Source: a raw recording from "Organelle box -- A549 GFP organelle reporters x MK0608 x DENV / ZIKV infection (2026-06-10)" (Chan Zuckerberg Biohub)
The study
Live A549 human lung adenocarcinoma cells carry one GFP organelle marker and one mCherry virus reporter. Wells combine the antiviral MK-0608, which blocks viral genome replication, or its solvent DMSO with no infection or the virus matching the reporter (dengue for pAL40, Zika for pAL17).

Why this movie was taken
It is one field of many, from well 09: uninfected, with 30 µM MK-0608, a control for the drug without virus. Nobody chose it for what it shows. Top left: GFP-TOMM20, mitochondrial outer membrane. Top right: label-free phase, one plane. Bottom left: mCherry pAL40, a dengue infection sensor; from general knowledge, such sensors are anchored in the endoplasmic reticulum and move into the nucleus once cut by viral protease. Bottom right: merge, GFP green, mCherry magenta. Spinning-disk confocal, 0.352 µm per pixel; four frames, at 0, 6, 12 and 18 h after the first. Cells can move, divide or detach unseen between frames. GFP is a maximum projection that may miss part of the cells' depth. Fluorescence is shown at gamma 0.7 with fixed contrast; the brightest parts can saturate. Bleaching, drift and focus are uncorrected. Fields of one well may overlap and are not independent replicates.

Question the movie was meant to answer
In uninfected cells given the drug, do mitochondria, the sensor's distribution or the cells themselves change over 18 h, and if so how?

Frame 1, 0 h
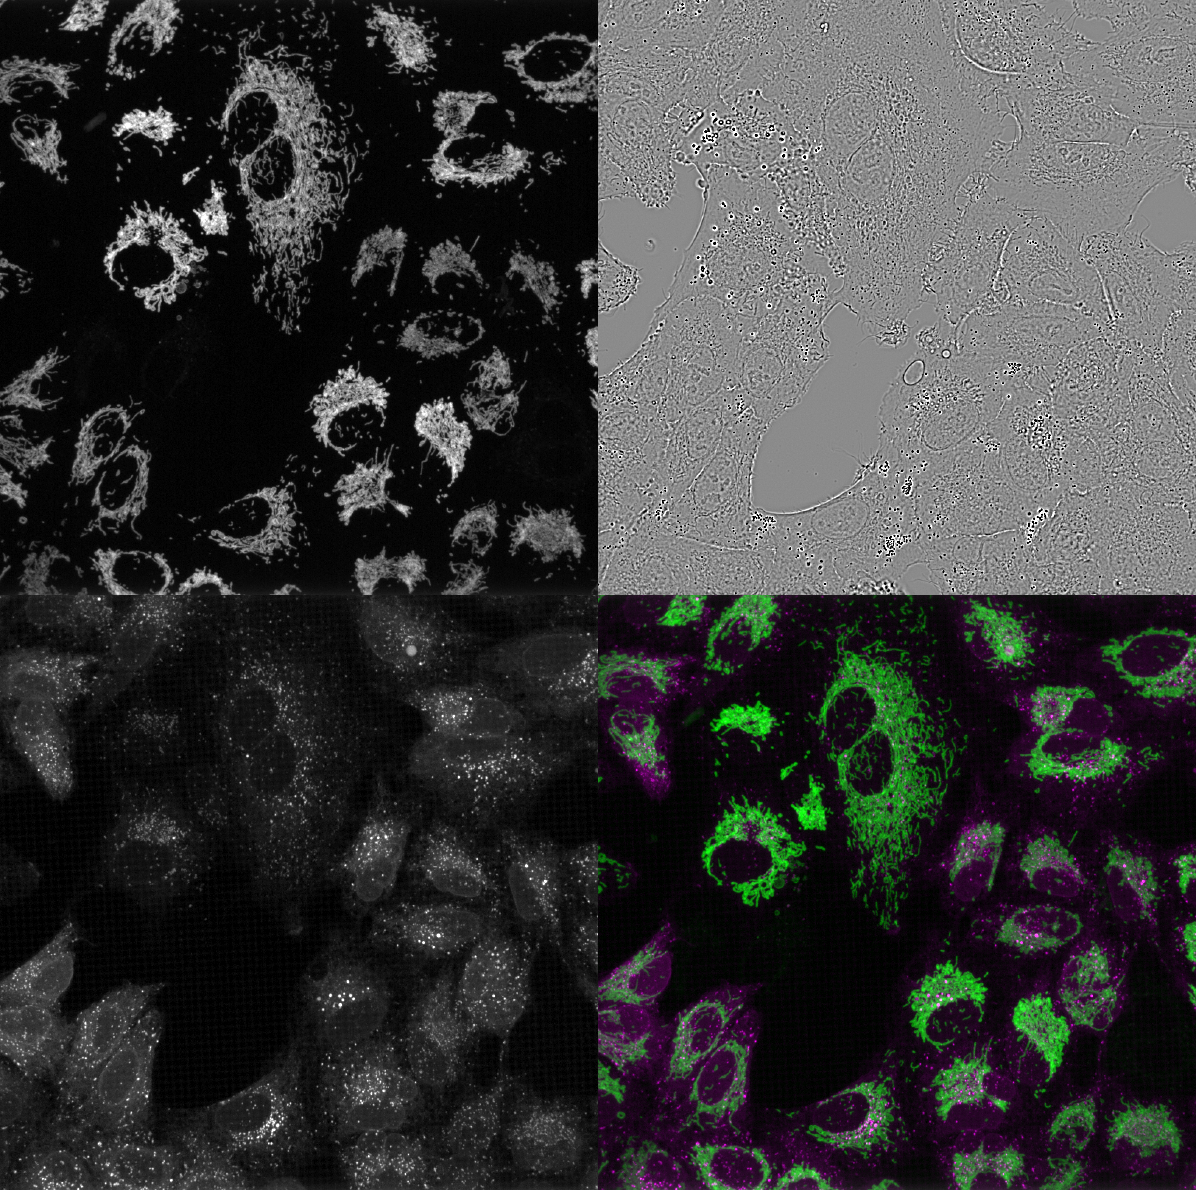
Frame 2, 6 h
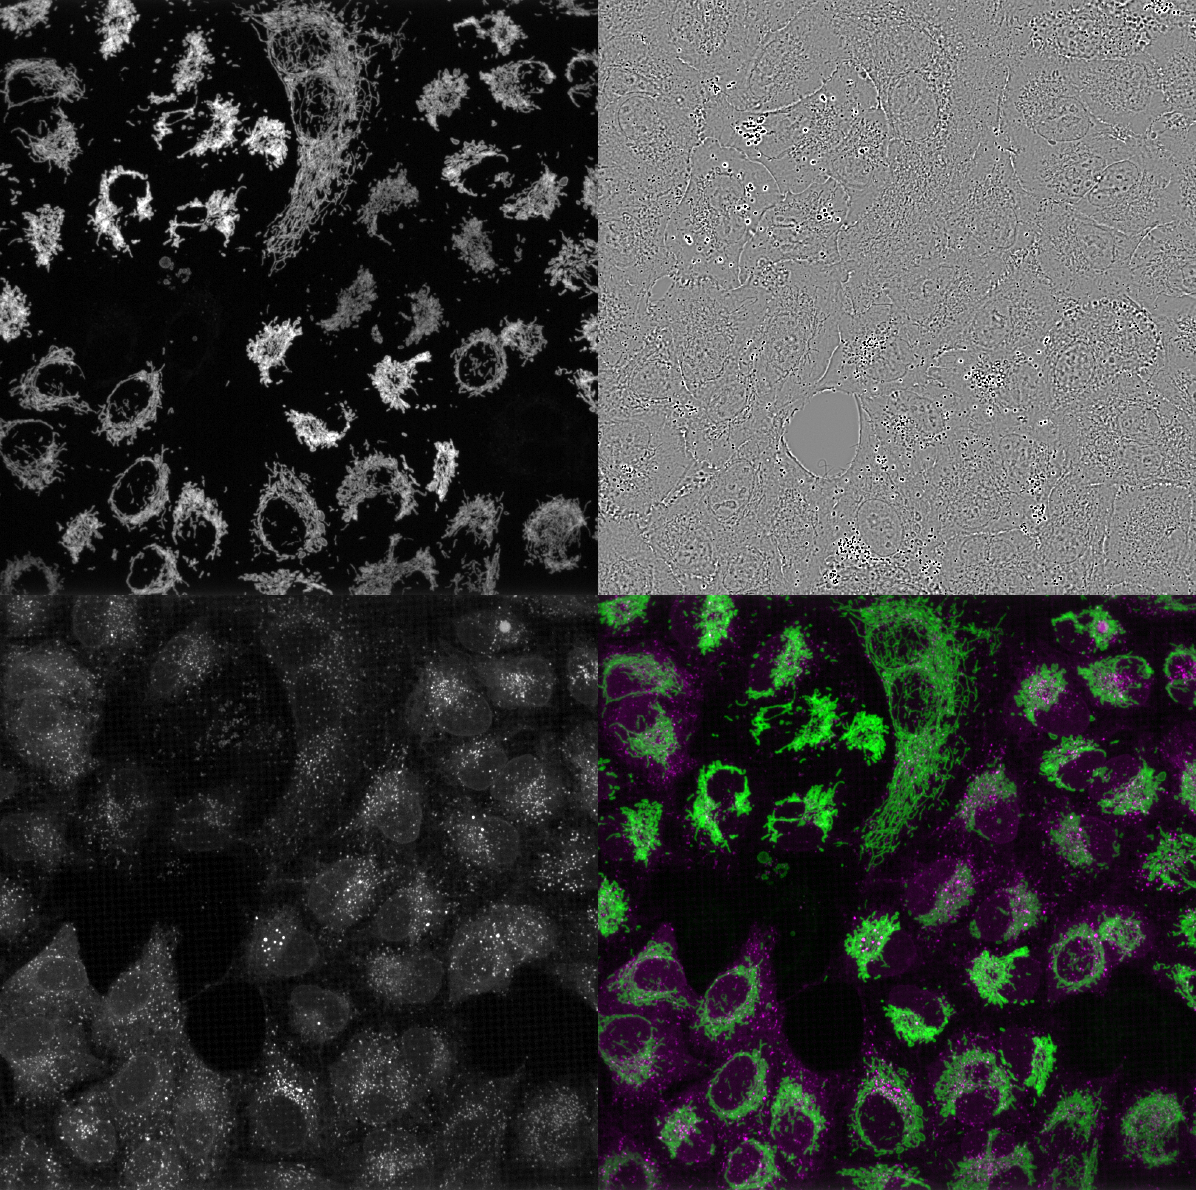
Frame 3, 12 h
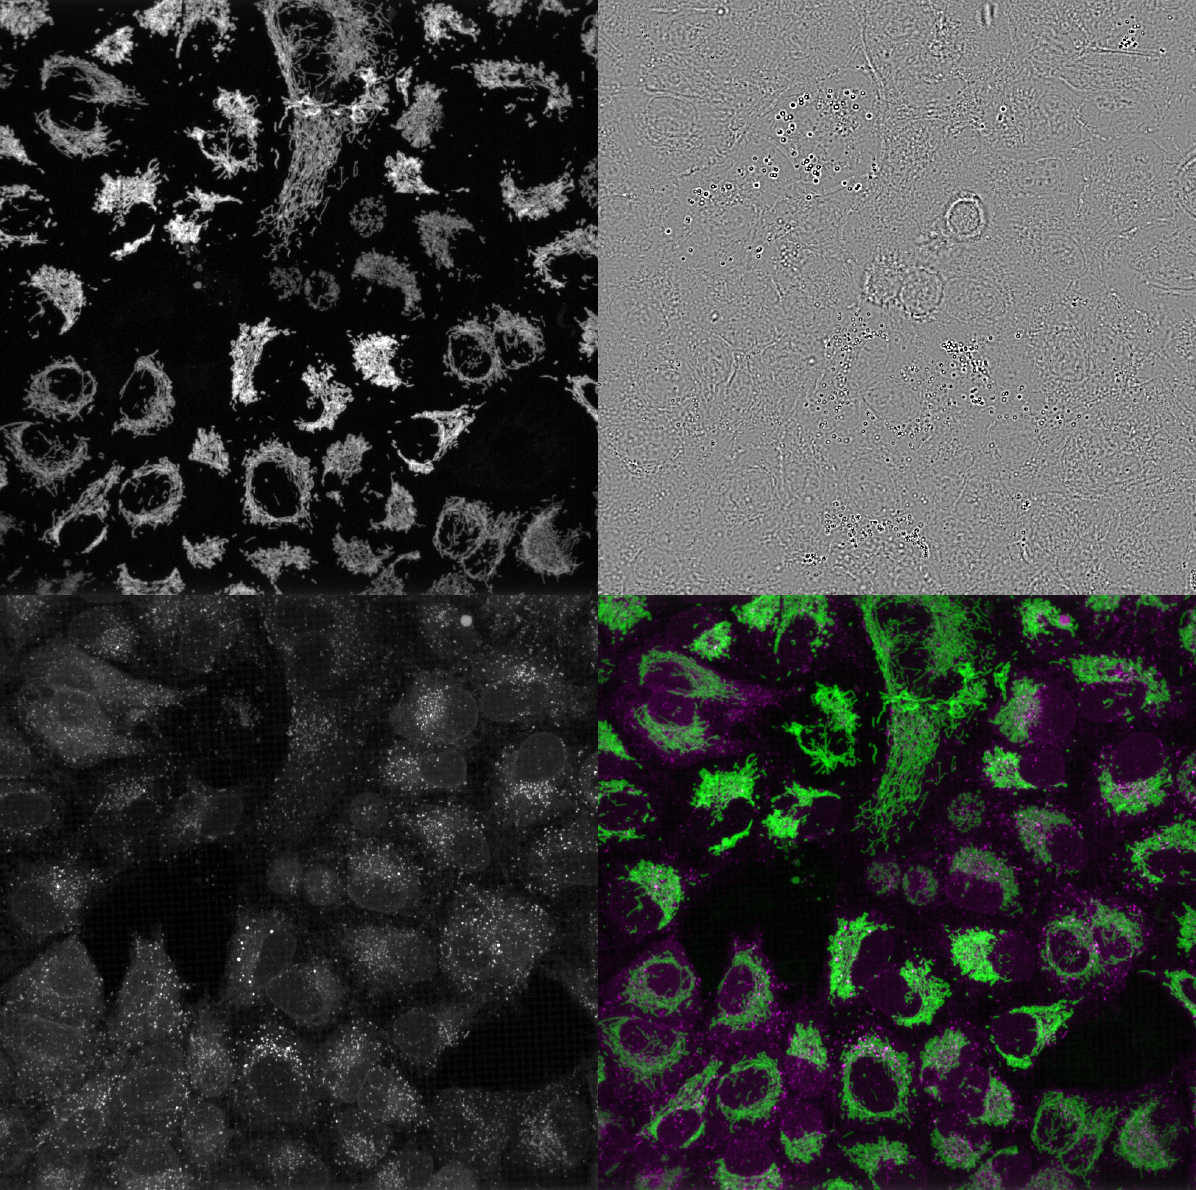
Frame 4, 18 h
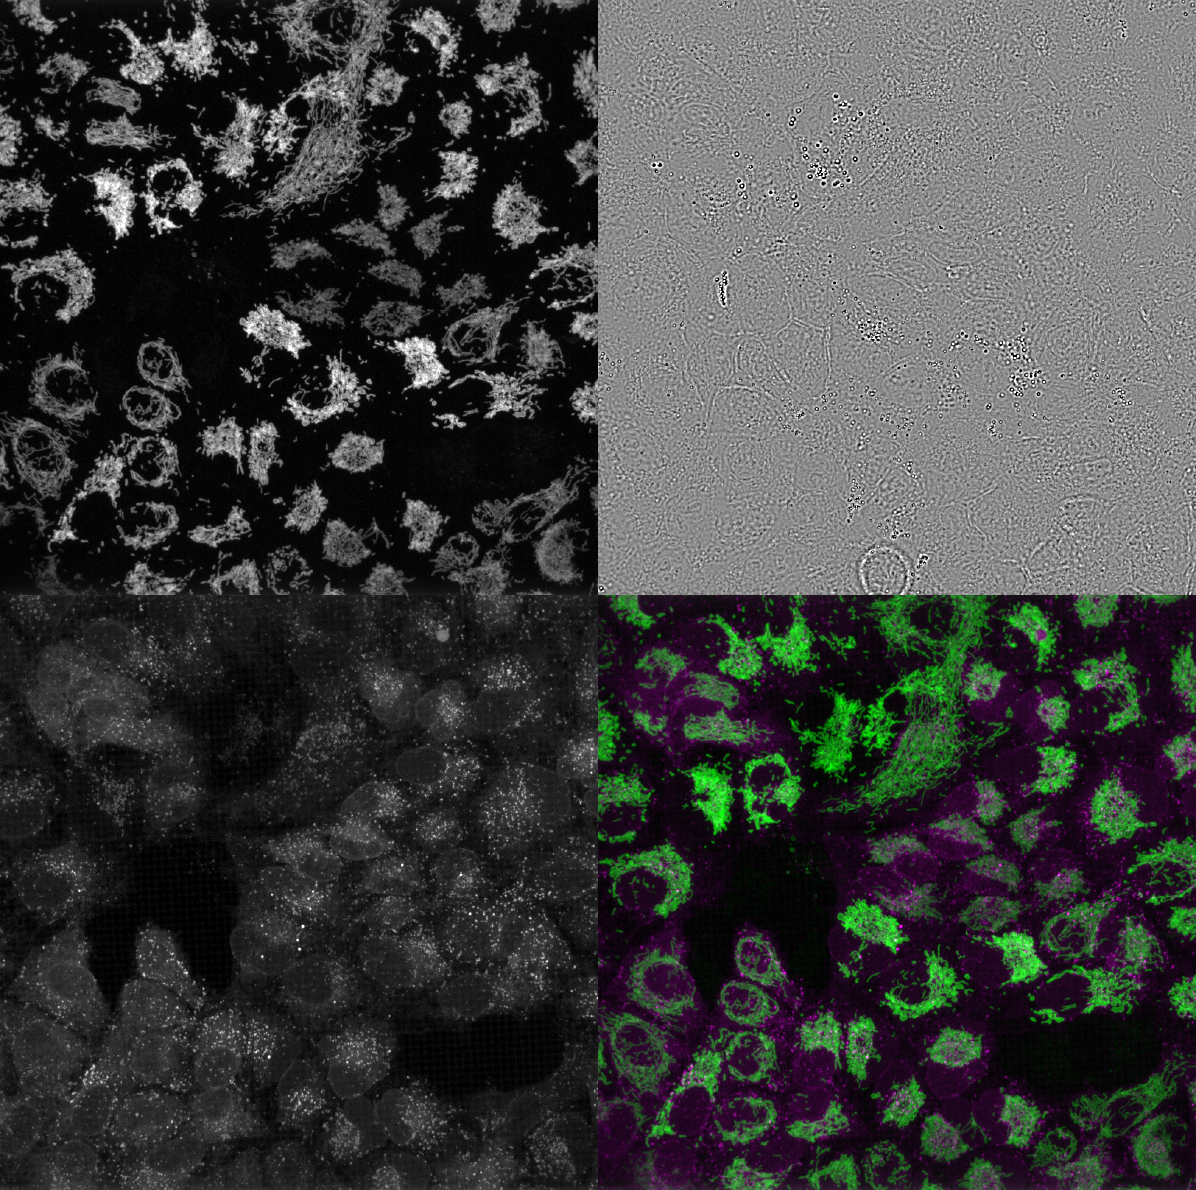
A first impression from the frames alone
Giant cell's mitochondria change from short separate threads to a long parallel network that then fans out. At 0 h the tail and one flank hold many short, separate TOMM20 threads around a dense perinuclear network. By 6 h the cell is narrower and the tail holds long, roughly parallel, cross-linked filaments. These persist at 12 h and swing and fan out by 18 h. Neighbours show no matching switch. Inference: the cell polarised and its mitochondria fused or aligned on microtubules. Alternatives are transport of an existing network into the tail, or narrowing that packs separate threads until they look connected. If real fusion is involved, a polyploid cell under nucleoside-analogue exposure might be hyperfusing as a stress response, but this single cell cannot show that.

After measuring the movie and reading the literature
Giant cell's mitochondria crowd together as it narrows
In one very large cell, scattered short mitochondria at the tail became a denser, longer-looking mesh as the cell narrowed over six hours; crowding could account for much of this, the result is not unusual for these cultures, and four frames cannot show whether the mitochondria really fused.

What cannot be settled comes first. Showing fusion needs content mixing or minute-scale imaging, and a drug link needs counts of giant cells in drug and DMSO wells. Neither is possible here, and the finding rests on one cell over one 6 h step.

That cell is unusually large, with two nuclear voids, in an uninfected, MK-0608-treated field. At 0 h a dense network surrounds the nuclei, with short separate threads in the distal tail and right flank. At 6 h the cell is narrower and the tail holds longer, cross-linked threads. The distal rise in apparent length appears at four of four thresholds, and the surrounding field shows no matching change in sharpness or connectivity.

Three parts of the description need correcting. The threads were already parallel at 0 h: coherence is 0.32, 0.31 and 0.33, then 0.18 at 18 h. The proximal tail was already a connected mesh, and the flank shows no rise in length by 6 h. Persistence holds at only two of four thresholds; at the middle one the values are 12.7, 85.1, 19.7 and 14.5 µm.

The simplest biology is a change of cell shape. Total tail thread length is nearly constant while area shrinks and density rises. Because this is a 2D projection, crowding alone can create apparent joins. When the 0 h threads are packed to the observed length and density, 3-17% of simulations reach the observed apparent length and 11-22% reach free ends as low. Compared with equally dense windows in five other movies, the 6 h tail lies at the 83rd to 90th percentile: high, but ordinary.

Some results go against pure packing. The observed length exceeds the simulated median at every threshold and the 95th percentile at one. Density predicts apparent length only weakly across fields (rho about 0.25). One DMSO large cell elongated strongly (aspect 1.48 to 3.26) without a robust rise. So some joining, or import of the central network, may well be added; I give crowding as the main cause about 60%.

Nothing supports a drug effect. Apparent connectivity falls over 18 h in all five uninfected movies measured, with or without drug, the opposite of hyperfusion. MK-0608's class can inhibit mitochondrial transcription, but no effect is seen here.

The record has no paper and a search found none. The nearest opened work is a model predicting fused centres and fragmented peripheries that switch with transport; alignment with microtubules is established elsewhere. What remains new is one live example with its mechanism untested.

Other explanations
1. Real fusion or growth of the distal threads is a main contributor. For: excess over packing in direction at 4 of 4 thresholds; loops at the 6 h tip look joined. Against: the excess is beyond the 95th percentile at only 1 of 4 matched thresholds; it falls back by 12-18 h at stricter thresholds. Needs photoactivated matrix signal: not possible here. About 40%; can coexist with packing.

2. The existing network was moved into the tail. For: a connected mesh already filled the proximal tail at 0 h and 6 h is ample. Against: no feature identifies the same threads. About 40% as a contributor.

3. Drug-induced hyperfusion in a polyploid cell. Needs a count of giant cells in drug and DMSO wells: too few here. For: related 2'-C-methyl nucleotides inhibit mitochondrial RNA polymerase. Against: in main and the four other uninfected movies (three MK-0608 and two DMSO in all), apparent connectivity falls over 18 h. About 3%.

4. Focus, saturation or projection as main cause. Width and surrounding field are stable: about 5%. Projection overlap as a part of the apparent joining is expected, and is what the packing test measures.

5. Two overlapping cells. Shared outline and uniform signal argue against: about 15%, not excluded.

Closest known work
PMC4565121 (passages opened) is nearest: a model of mitochondria on microtubules predicts a fused, branched centre and linear, fragmented periphery, switching with transport bias and requiring enough mitochondria. Same: the 0 h centre-periphery pattern. Differs: theory. What is left as new is only a live single-cell example, with fusion unproven.

PMC10008531 (passages opened): mitochondria follow local microtubule direction in Xenopus melanocytes. Same: parallel alignment. Differs: cell type; no narrowing over time.

PMC5578198 (passages opened): review of cytoskeleton and stretch effects on the network. Same principle; no such cell.

PMC11162196 (passages opened): micropatterns change spreading and mitochondrial networks in stem cells. Differs: other cells; no tracked shape change.

PMC6199859 (passages opened): giant multinucleate A549 cells after staurosporine. Differs: no mitochondrial result in the passages returned.

PMC3499576 (passages opened): antiviral ribonucleosides inhibit mitochondrial RNA polymerase; MK608 named in the introduction. No morphology in the passages read.

PMC4750701 (opened): only reference-list text matched. PMC13336329 (not opened; opening seen): review of stress-induced hyperfusion.

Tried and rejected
Whole-tail connectivity as a fusion measure: rejected, because the proximal tail is one object at 0 h and values swing with threshold. Field focus: rejected. Field-wide hyperfusion: rejected; weighted length falls from 0 to 18 h in 5 of 5 uninfected movies measured. Onset of alignment: rejected. First packing null held 22-29% less length than observed at the median relative to the simulation, so it was repeated with length and density matched; matching copies existing threads, which may itself favour overlap. Empirical windows were not restricted to single cells. DMSO cell as a quantitative repeat: rejected. One script returned nothing and was rerun as 32-33.

